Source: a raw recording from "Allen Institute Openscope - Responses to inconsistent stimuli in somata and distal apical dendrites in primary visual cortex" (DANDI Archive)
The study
Mice were habituated to head-fixation on a running disc and to repeating visual sequences. Inconsistent events were then introduced during two-photon imaging of pyramidal neurons in primary visual cortex, in cell bodies or distal apical dendrites of layer 2/3 or layer 5. It asks how these compartments respond to pattern-violating stimuli and how this changes with experience.

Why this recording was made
It is one of 50 sessions from 13 mice, not chosen for what it shows. An awake 86-day-old female (Cux2-CreERT2;Camk2a-tTA;Ai93) is imaged at layer 2/3 cell bodies, 175 µm deep. The single grey panel is GCaMP6f fluorescence, brighter when calcium rises. Gabor images A, B, C, D, then grey, last 0.3 s each and repeat every 1.5 s (first A at 1.0 s); mean orientation varies between repeats. An inconsistent image (other patch positions, orientation turned 90 degrees) replaces D at 18.4 and 19.9 s. Running was near 0-1 cm/s; pupil diameter was also recorded. The clip is a 47.47 s excerpt of 160 frames, each averaging 9 raw frames (about 0.3 s), so faster changes are blurred. Pixels are 0.781 µm; motion-corrected, lightly smoothed, fixed contrast.

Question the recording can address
Does fluorescence of layer 2/3 cell bodies change during the sequences, the inconsistent images or changes in running and pupil, and in which cells?

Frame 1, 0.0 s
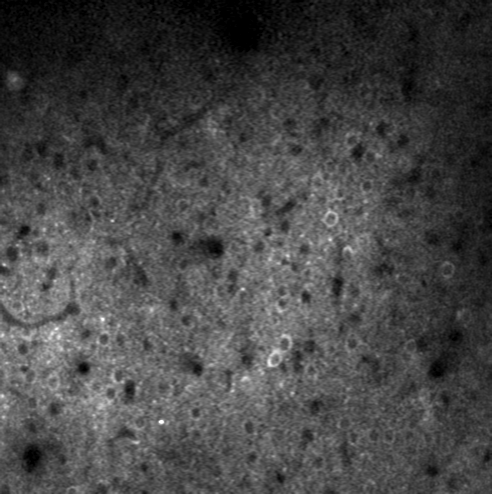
This is layer 2/3 of an awake mouse's primary visual cortex, where Cux2-lineage pyramidal neurons carry GCaMP6f. The sensor sits in the cytoplasm and is largely kept out of the nucleus, so cell bodies appear as rings around dark centres, embedded in a glow from their intermingled dendrites and axons. Dark curved or elongated tracks are probably blood vessels, and some smaller dark spots are likely unlabelled cells, including interneurons and glia, or vessels in cross-section.

When a pyramidal cell fires, calcium enters through voltage-gated channels and the cytoplasmic ring brightens, then fades over hundreds of milliseconds as calcium is cleared. These neurons combine feedforward visual input with local inhibition, feedback and arousal-related signals. In other work, layer 2/3 firing is typically sparse and orientation-selective. The experiment asks whether breaking a familiar A-B-C-D sequence alters that activity, and in which cells.

Now, one second before the first A in this excerpt, most somata are barely brighter than the neuropil, consistent with low calcium. A touching pair of cells and one farther away stand out as bright rings with dark nuclei. They may be recently active or simply express more sensor; one frame cannot separate these, but later changes can.

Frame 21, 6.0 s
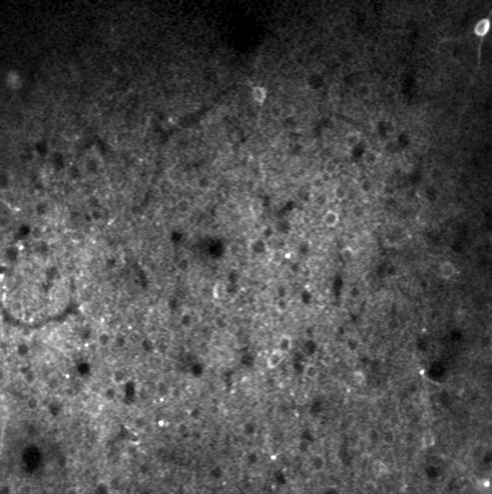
The tissue switches into a more active state at the end of this interval. Between 5.7 and 6.0 s the diffuse glow of dendrites and axons across the field rises by about 12% within one frame, and scattered bright puncta, probably neurites crossing the plane, appear with it. Over the same seconds the pupil widens (2 s means 0.32, 0.37, 0.45, then 0.68 mm) and slow walking begins, so rising arousal probably drives it; in other mice arousal first depolarizes primary visual cortex [PMC5883328]. A small brain movement could contribute.

Before that, a few pyramidal cells fire strongly and briefly while their neighbours stay quiet. Around 3.0 s, during B, a soma beside an elongated vessel saturates, and a second soma fills along with two long dendrites, which suggests spikes back-propagating into them; both are near background by 3.9 s. A different ring fires at 4.2 s. At 6.0 s, again during B, a ringed soma with a thin process at the field corner, another soma and a weak central ring are active. Changing cells fit sparse tuning, since mean orientation varies between repeats, but spontaneous firing is possible.

The touching pair keeps its absolute brightness and only loses contrast against the brighter neuropil, which favours high sensor expression or steady calcium over one recent transient.

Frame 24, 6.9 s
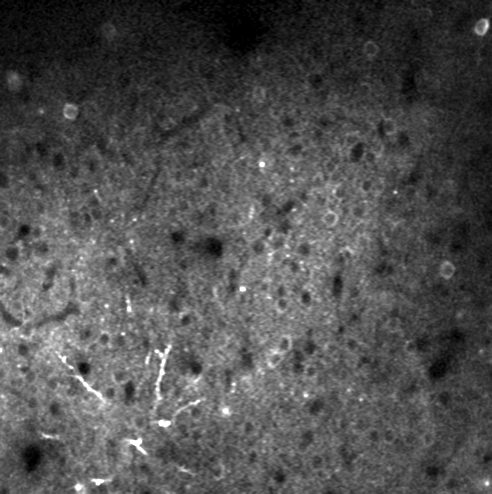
Several dendritic branches in one patch of tissue fill with calcium together, most likely because a single pyramidal neuron with an out-of-plane soma fires a strong burst. They are dim at 6.3 s (during C), little changed at 6.6 s (D), then very bright at 6.9 s, early in the grey. The segments point roughly toward a common centre, as one arbor cut by the plane would. Such synchrony favours back-propagating spikes or a widespread dendritic calcium event over input to one branch, though several coactive cells remain possible. The two steps suggest a few spikes followed by a larger burst.

Elsewhere, active cells turn over: the field-edge soma dims and loses its visible process, the weaker soma from 6.0 s fades, and two other somata brighten by 6.9 s. This fits delayed responses to C or D, or spontaneous firing; one repeat cannot decide. No inconsistent image has been shown, so none of this reports pattern violation.

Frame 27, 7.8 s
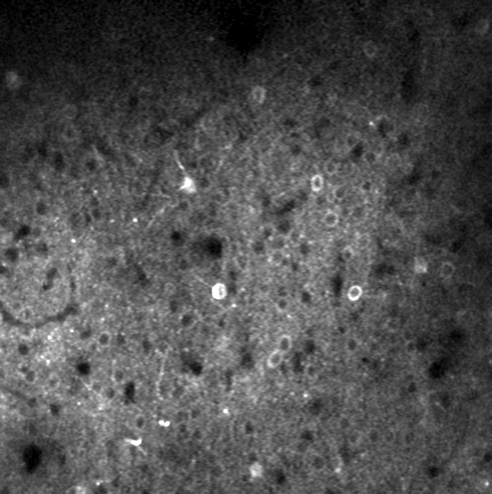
Another sparse set of pyramidal cells fires as the fifth sequence begins, while the previous set clears its calcium. During A (7.2 s) these cells are near background. By 7.5 s (B), a triangular soma with a thick process and a centrally placed ringed soma have lit up, and both are brighter at 7.8 s (C), when two more rings appear abruptly. The central ring was already weakly active at 6.0-6.6 s, so it fires more strongly in this repeat, perhaps because the orientation has changed. The triangular cell looks filled, probably because the plane grazes its cytoplasm where a dendrite leaves; nearby branches brighten with it and may be its own. Onsets at B and C fit responses to A or B in the first pair and to B or C in the second, but spontaneous firing remains possible.

The earlier arbor stays bright through 7.2 s, then its segments dim together, supporting one shared event. Thin branches are nearly gone by 7.8 s while thick pieces persist, perhaps because thin dendrites clear calcium faster, although display saturation could exaggerate this. The neuropil stays about 11-13% above its starting level, so the heightened state continues, while the touching pair barely changes.

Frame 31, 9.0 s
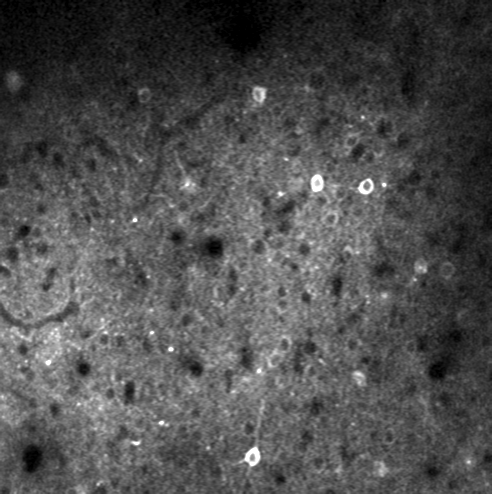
Activity keeps passing between sparse sets of pyramidal cells as the fifth sequence ends and the sixth begins, with the pupil near its widest (0.76 mm) and the mouse walking slowly. One soma, faint at 7.8 s, brightens through D (8.1 s), with a thin process, and peaks in the grey (8.4 s), so C or D could have driven it. Meanwhile the earlier cells clear calcium at different rates: one ring nearly vanishes by 8.1 s, while the central soma fades until 8.7 s, probably after a stronger burst.

During A (8.7 s) a quiet cell lights up abruptly. By B (9.0 s) another soma, only faintly visible before, fills along with its long process, suggesting a burst invading a dendrite. One cell active at C of the last sequence falls to near background in the grey, then returns by A and saturates at B. Its shifted timing argues against simple locking to one image position, though changing orientation or spontaneous firing could explain it.

The touching pair holds its own brightness while the neuropil around it stays raised, so its weaker contrast does not mean that its calcium has fallen.

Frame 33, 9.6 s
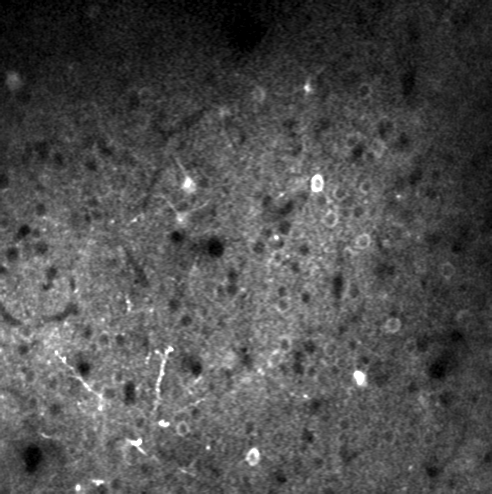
The pyramidal population passes activity on again, and the dendritic arbor fires what is probably a second burst. Through C (9.3 s) only its thick pieces glow; by D (9.6 s) several long branches fill together, in the same layout as at 6.9 s, so the same cell very likely returns. It is again late in a sequence, but two events cannot establish a preference for C or D.

Somata follow separate courses. One cell climbs from faint at B to saturation at D, while the triangular cell of 7.8 s fires again and peaks at C, its process filling with it. A neighbour with two dendrites appears only at D. One saturated ring falls almost to background by C, and the cell that filled its long process at B clears later.

Some vessel outlines differ slightly at 9.6 s, so a small depth movement is possible, but the touching pair keeps its brightness. Such movement therefore hardly explains the arbor, whose branches match those seen before, although it makes faint single-frame onsets, such as the two-dendrite neighbour, less certain.

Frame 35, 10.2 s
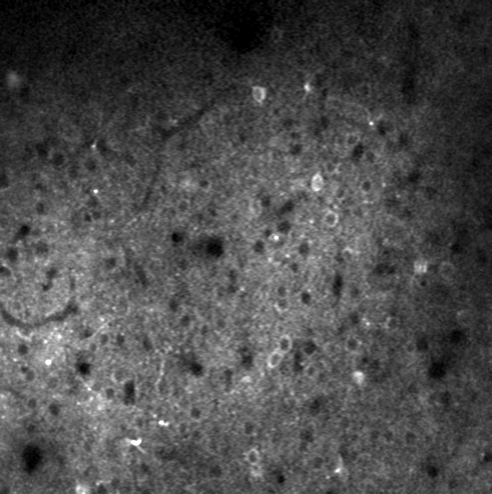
Most recently active pyramidal cells are now clearing calcium through the grey and into A of the seventh sequence. The arbor's branches dim together in the grey (9.9 s), and by A (10.2 s) only faint traces and a few thick pieces remain, repeating its earlier decay and supporting one shared burst. The ring that saturated at D stays bright through the grey, then fades. A second saturated soma is already dimming in the grey.

A few cells go the other way. One soma brightens stepwise from D through A, and another, with a short process, peaks in the grey. Both began before A, so D or spontaneous firing is likelier than A.

The two-dendrite neighbour almost vanishes within one frame and the triangular cell dims sharply, leaving a faint blur. The touching pair is unchanged over these frames, so much of this loss is probably calcium clearance after brief firing, although a slight depth movement could have helped to hide the fainter neighbour.

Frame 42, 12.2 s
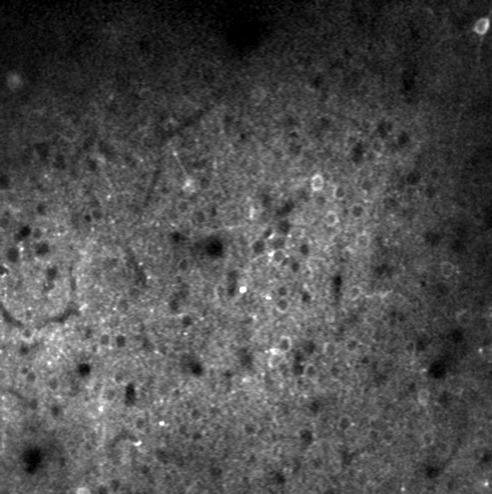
One pyramidal cell dominates this interval with a strong burst late in the seventh sequence. Its ring fades to faint by C (10.7 s), then saturates by the grey (11.3 s), even over the nucleus. That filling is probably display saturation and out-of-focus light, not sensor entering the nucleus. The ring then re-emerges and dims over about 0.9 s as the cell clears calcium, so its brightness during the next A and B is mostly leftover signal. C or D could have driven it, or spontaneous firing.

Other cells respond more briefly. Two rings light up at B (10.4 s); one fades at C while the other persists and a third appears, and all three are dim by the grey. A soma at the field corner, faint at B of the eighth sequence, brightens with a thin process by C (12.2 s).

The dendritic arbor does not flare in the grey this time, which argues against a fixed response to late-sequence images, although orientation differs between repeats.

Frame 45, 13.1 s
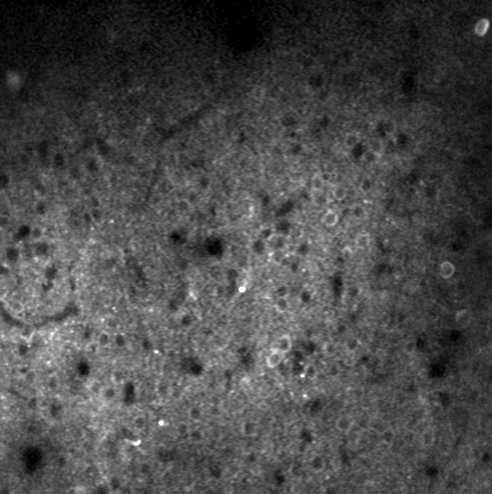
The pyramidal population falls fairly quiet as the eighth sequence gives way to the ninth, and most active cells clear calcium. The corner soma is the exception at first: its burst builds through D (12.5 s), when its process also stands out, then the process fades in the grey (12.8 s) while the soma stays bright and only dims by A (13.1 s). The process probably loses signal sooner because its larger surface-to-volume ratio speeds calcium extrusion. Its rise began by C, so B or C could have driven it, or spontaneous firing.

The dendritic arbor probably fires again, but weakly. Parts of its two longest branches, faint at D, light up in the grey and vanish by A. This is its third event at D or in the grey, after 6.9 and 9.6 s, which hints at late-sequence drive, although it missed the sequence in between.

The bright ring among the central cells fades through D to near background by the grey, and the triangular cell, faintly active at 12.2 s, disappears within one frame. Vessel outlines differ at 12.2 s, so depth movement may contribute to that loss.

One isolated ring toward the field edge strengthens modestly by A, having started earlier, so this A alone cannot explain it.

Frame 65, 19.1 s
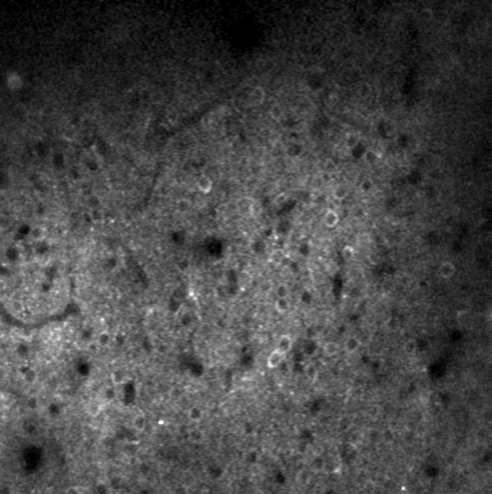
The pyramidal population meets its first pattern violation with no broad response: in the 0.7 s after the inconsistent image begins, neuropil and the number of active cells stay within the range of ordinary repeats. Two somata do brighten. A small filled one lights up in the frame beginning 0.1 s after onset and is fading by 18.8 s; a ring, faint at first, saturates at 18.8 s and is dim, with one edge brightest, by 19.1 s. Both could reflect the violation, preceding C or spontaneous firing; the ring also fired at 4.2 s, when nothing was inconsistent.

Comparable sparse events preceded it. One ring is bright at 13.7-14.0 s; the lone cell brightens briefly at 14.6-14.9 s, so it too can fire. At C of the tenth sequence (15.2 s), another ring, a soma with a process and an intensely filled cell are active together. The filled cell has almost vanished by 16.1 s, so a strong, brief burst is likelier than permanently high sensor expression. At 16.4 s (B) a small soma fills with its radiating dendrites, which begin to show again at 19.1 s. The cell beside the vessel, active at 3.0 s, saturates at 17.9 s (B), before the violation.

The corner soma stays bright through 14.0 s and is gone by 15.2 s, suggesting repeated firing rather than one short burst. The touching pair holds steady. Pupil size narrows slowly to 0.61 mm as the overall glow falls back to its starting level.

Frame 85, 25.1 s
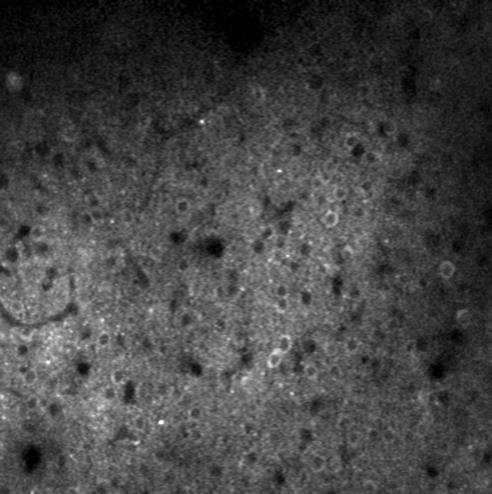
The population stays sparse and quiet after the second violation, with no visible population-wide response. In the second after 19.9 s the number of active spots (8) lies within the range of ordinary repeats (4-12), and the neuropil does not step up. Two somata do brighten in the frame that covers most of the inconsistent image (20.0 s). One, near the field edge, fades within 0.6 s, and a single event cannot show that the violation caused it. The other, irregular in outline, brightens more strongly at an ordinary D (21.5 s), so its activity is not specific to violation.

The small soma with radiating dendrites peaks at 19.4 s and again at 20.9 s. Both are B frames, as was its burst at 16.4 s, so it probably responds to A or B of ordinary sequences rather than to surprise.

A blurred spot, probably a dendrite or soma near the plane, brightens weakly at 19.7-20.0 and 21.5 s, then flares at D and into the grey (23.0-23.3 s). It also peaked late in sequences at 11.0 and 14.0 s, which hints at drive by C or D. The cell that was filled at 15.2 s (C) returns as a ring at 24.2 s, again C, and is near background by 25.1 s.

At 25.1 s, two new puncta probably mark active neurites, while the touching pair and lone cell hold steady. The pupil has narrowed to about 0.5 mm.

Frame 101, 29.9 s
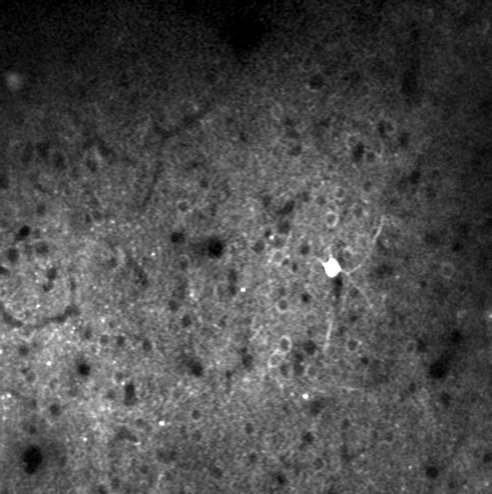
One pyramidal neuron fires what is probably a strong burst during B of the current sequence. Its soma, beside an elongated vessel, is indistinguishable from neuropil at 29.0 s, weakly bright at 29.6 s and saturated by 29.9 s, and calcium fills two long dendrites; an aligned segment nearby is probably its own too. This is probably spikes back-propagating into the arbor. The same cell fired at B at 3.0, 17.9 and 25.4 s, so A or B probably drives it in some repeats. The last violation began 10 s earlier, so it need not signal one.

The surrounding neuropil brightens too, to about 10% above its starting level at 29.9 s, as the pupil widens from about 0.52 to 0.67 mm. This resembles the change at 6.0 s and suggests that arousal is rising again. Vessel outlines also shift slightly, but the touching pair changes little, so depth movement is too small to explain the flare.

Before it, the population was quiet at 26.0-26.6 s. The irregular soma, with a trailing process, fires strongly at D (27.5 s) and is gone by 28.4 s; it was also active at D at 20.0 and 21.5 s. Another small blurred spot brightens at D (29.0 s).

The field-corner ring brightens at D of 27.5 s and again at 29.0-29.3 s and is dim at the A and B frames between. This hints at a late-sequence response, perhaps to C, but tissue movement at the field edge could mimic it.

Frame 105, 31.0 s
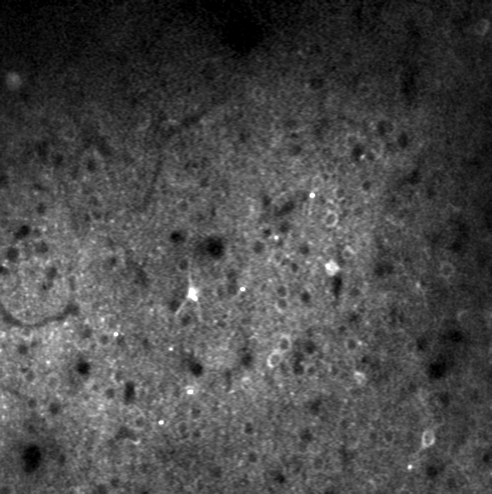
Strong firing passes from one pyramidal cell to another late in the sequence. The cell that burst at B loses its visible dendrites by C (30.2 s), but its soma stays bright through the grey (30.8 s) and dims clearly only by the next A (31.0 s). Thin dendrites probably clear calcium faster. Vessel outlines are similar at 29.9 and 30.2 s, and the dendrites are still absent at 30.8 s, so depth movement is an unlikely cause of their loss.

A second cell, the one with radiating dendrites that fired at 16.4, 19.4 and 20.9 s, is only a faint spot at C and slightly brighter at D (30.5 s). Then its soma and dendrites fill together in the grey. This suggests a few spikes followed by a burst spreading into the dendrites. Its earlier bursts came at B, so this one is out of its usual phase; C, D or spontaneous firing could have driven it, perhaps helped by raised arousal. By A it is already dimming.

Near the lone cell, another ring appears in the grey and nearly vanishes by A. A ring with a process near the field edge, faint in the grey, brightens by A, too early for A alone to explain it. Most somata stay quiet.

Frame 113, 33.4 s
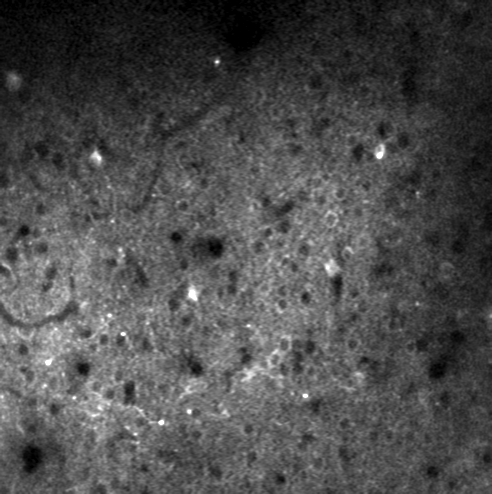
Two pyramidal cells burst in turn, then several dendritic branches fill with calcium. One member of the touching pair, at its usual level during B (31.3 s), saturates as a ring by D (31.9 s) and returns to near that level by the next A (32.5 s). Its partner hardly changes, so this is real firing, not a depth shift. The quick return suggests that its resting brightness is mostly sensor expression or stable calcium.

The cell with radiating dendrites dims slightly at A, brightens again at B (31.3 s), and falls to a faint spot by 32.5 s. It then fires again at B (32.8 s) and is still bright at C (33.1 s). Its dendrites fade before its soma. Apart from the burst in the grey, its bursts keep coming at B, so A or B probably drives it.

At D (33.4 s) several thin, kinked branches appear abruptly, some beside the touching pair. They lie in the same region as the earlier arbor but do not overlap its branches, so they probably belong to other neurons or to other dendrites. The neuropil rises with them, to about 9% above its starting level, while the pupil stays wide (0.66 mm), so a brief rise in overall excitability is possible. One soma that began at C brightens, and the irregular soma fires again at D, as at 27.5 s. These events come over 13 s after the last violation.

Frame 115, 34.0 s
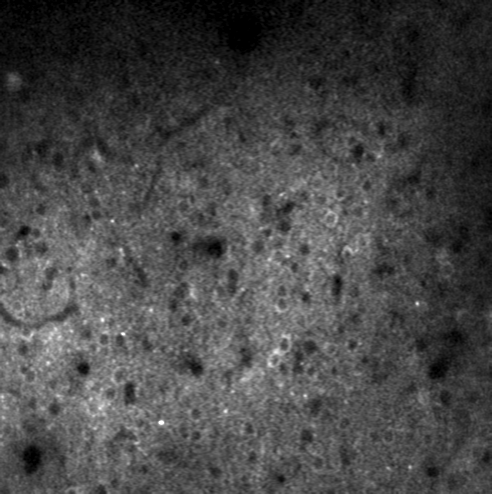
The pyramidal population falls nearly silent as this sequence ends, with most cells clearing calcium through the grey (33.7 s) and into the next A (34.0 s). Two filled somata, the irregular one and the one with radiating dendrites, dim in steps over both frames, as expected for cytoplasmic calcium being extruded and buffered after a burst. A saturated ring and another bright soma instead fall to less than half their signal or lower by the grey and are near background by A. That is fast even for GCaMP6f and fits a brief burst that had already ended. The touching pair keeps its brightness, so the loss is probably clearance rather than cells moving out of the plane.

The thin branches weaken together in the grey and are largely gone by A, which suggests that they shared one brief event. A bright punctum remains among them, but it was just as visible before the branches appeared, so it is probably stable fluorescence. The neuropil falls too, from about 9% to 1% above its starting level, so the whole tissue quietens with them.

One star-shaped cell appears only in the grey and largely fades by A, perhaps firing briefly or passing through focus.

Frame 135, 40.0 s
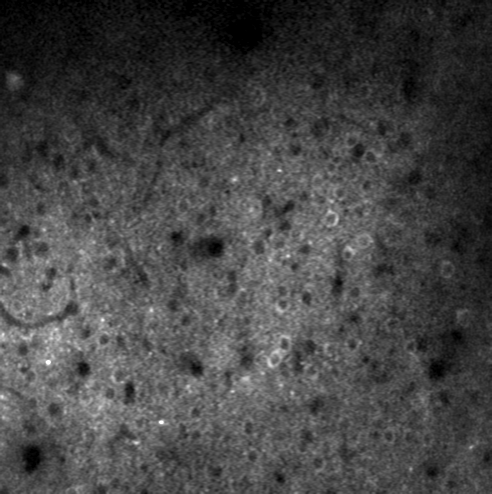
Firing stays sparse, but several pyramidal cells return at their own sequence phase. One ring is not visible during A (34.0 s), is strong at C (34.6 s), weaker at D, and saturates again at C of the next sequence (36.1 s), while the touching pair stays steady. It is back in the background by A (37.0 s), absent through the following sequence, and faint again at C-D (39.1-39.4 s). The same cell fired at C at 15.2 and 24.2 s, so B or C probably drives it, with strength perhaps set by each repeat's orientation.

The cell beside the elongated vessel fires at C and D (34.6-34.9 s) and again at D (36.4 s), and the cell with radiating dendrites returns weakly at its usual B (37.3 s). Two rings peak at 37.6-37.9 s and one near the field edge lights up at 39.1 s, probably brief bursts.

A punctum near the recurring ring flares at 37.0 s, weakens, and brightens again by 40.0 s, probably an active neurite. Another stays bright throughout, suggesting stable fluorescence rather than calcium transients. The overall glow drifts back to its starting level as the pupil narrows to 0.58 mm and walking stops, as it did after the earlier arousal episode.

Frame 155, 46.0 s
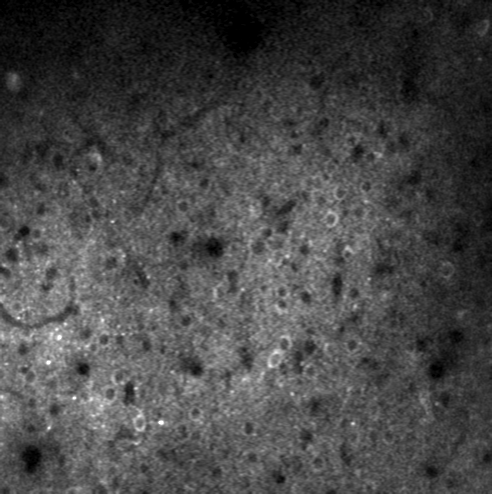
Brief firing keeps passing among a few pyramidal cells, and most of the strong ones have fired before. At B (40.3 s) the cell with radiating dendrites bursts again, with weaker returns at 43.3 and 44.8 s, all soon after A. At D (40.9 s) the irregular soma and a field-corner soma with its process brighten, as at earlier D's. Both return together at 45.4-45.7 s, late in a later sequence, and are fading during A at 46.0 s. This supports late-sequence drive in both.

Between B and C (41.8-42.1 s) the cell beside the elongated vessel saturates across its whole soma. It was quiet at 40.9 s and has gone by 43.0 s, so this was probably a strong, brief burst like the one at 29.9 s. One member of the touching pair fires at the same moment, falls back within 0.3-0.6 s, then fires a second time from 42.7 to 43.0 s, while its partner barely changes. This again supports real firing over a shared depth shift, and the second burst's later phase argues against locking to one image.

A new ring lights up at 46.0 s; a small punctum flares at D, then weakly at C (45.1 s). The pupil has narrowed below 0.5 mm and the mouse stands still, with neuropil near its lowest level, yet these repeated responses continue. The last violation was over 20 s ago.

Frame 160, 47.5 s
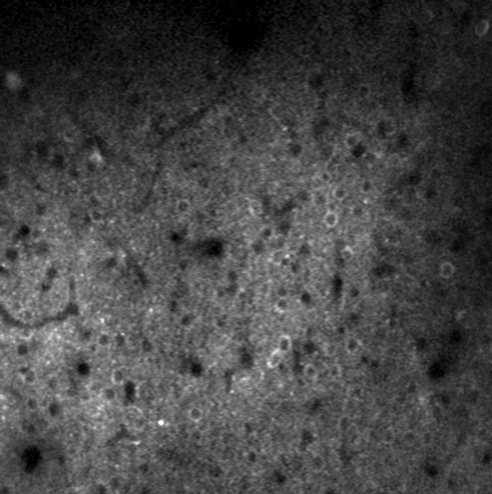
Two pyramidal cells fire late in this last full sequence, strengthening the case for a repeatable late-sequence response in both. The irregular soma fades by B, brightens at D (46.9 s), nearly saturates in the grey and is clearing calcium by A. It has now been active at D or in the frames beside it at 20.0, 21.5, 27.5, 33.4, 40.9, 45.4 and 47.2 s, so C or D probably drives it. The field-corner soma is faint from A through C (46.0-46.6 s), stands out as a bright ring with a process at D and in the grey (46.9-47.2 s), then dims by the next A. It too was active late in several recent sequences, although movement at the field edge remains possible.

Elsewhere, the ring bright at 46.0 s is gone by B, while another soma, the one that first peaked at 8.4 s, and a few thin neurites appear at C; the neurites vanish by D and the soma by the grey. The touching pair stays visible throughout. With all images expected, this is sparse, ordinary firing. The mouse is still and its pupil is at its narrowest since the first seconds (0.46 mm), which fits the low overall activity.

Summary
Layer 2/3 pyramidal neurons combine visual, recurrent and arousal-related inputs. Firing lets calcium into the cytoplasm, which GCaMP6f reports with a delay. Throughout the movie, activity passed among small sets of cells while most somata stayed near the neuropil level. At 6.0 s the neuropil brightened by about 12% in one frame, and the next five seconds were the most active: an arbor flared at 6.9 and 9.6 s, and weakly at 12.8 s, and many somata fired. Activity then declined, and the violations at 18.4 and 19.9 s brought no visible broad response. A second, weaker active period ran from about 29 to 35 s, with strong bursts at 29.9 and 30.8 s and thin branches lighting up at 33.4 s. Sparse firing then continued to 47.5 s. Bursts probably reflect spikes invading dendrites, followed by calcium clearance. Small depth shifts made some faint appearances ambiguous.

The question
Yes for the sequences, no visible population effect for the violations, and probably for arousal. The neuropil rose and fell by about 2% with each 1.5 s sequence, lowest at A and highest about 0.8 s after A began; the modulation scaled with baseline, so stray light from the screen is unlikely. Some cells repeatedly fired at one phase: the cell with radiating dendrites at B (11 of 13 peaks, including 16.4, 19.4, 32.8 and 40.3 s), a soma with a process mostly at B (22.4, 26.9 s), a ring mostly at C (15.2, 24.2, 34.6, 36.1 s) and the irregular soma near D (27.5, 33.4, 40.9, 47.2 s). Which image drives each is uncertain because calcium signals lag. Two somata brightened at 18.5-18.8 s and two at 20.0 s, but three of the four also fired without violations, and counts matched ordinary repeats; two events cannot exclude small responses. Overall fluorescence followed pupil diameter (r = 0.72 over 2 s bins), with both active periods falling during dilation and slow walking. This is only two episodes, and a walking bout in a later session of the same mouse showed no such rise.

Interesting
First, neuropil and arousal. In other work, neuropil responses are more reliable than those of neighbouring cells [PMC5519560], and dilation accompanies cholinergic and noradrenergic activity [PMC5105162]. I am fairly sure of the sequence-locked signal, less that arousal caused the step at 6.0 s, since movement or blood flow could add. Fine pupil, running and motion traces, with a calcium-independent marker, would separate these.

Second, one member of the touching pair fired at 31.9, 41.8 and 42.7-43.0 s while its partner changed little. I am fairly sure their activity differs. Close neighbours may receive different inputs, and their shared high baseline may reflect strong sensor expression. Repeated orientation tests, with neuropil and overlap correction, would check tuning.

Third, dendrites faded before their somata at 12.8 and 30.2 s. Faster extrusion from thin processes could shorten the dendritic signal. I am moderately sure of the order, less of the cause, because saturation and focus could mimic it. Fast, unsaturated multi-plane imaging could compare decay times.

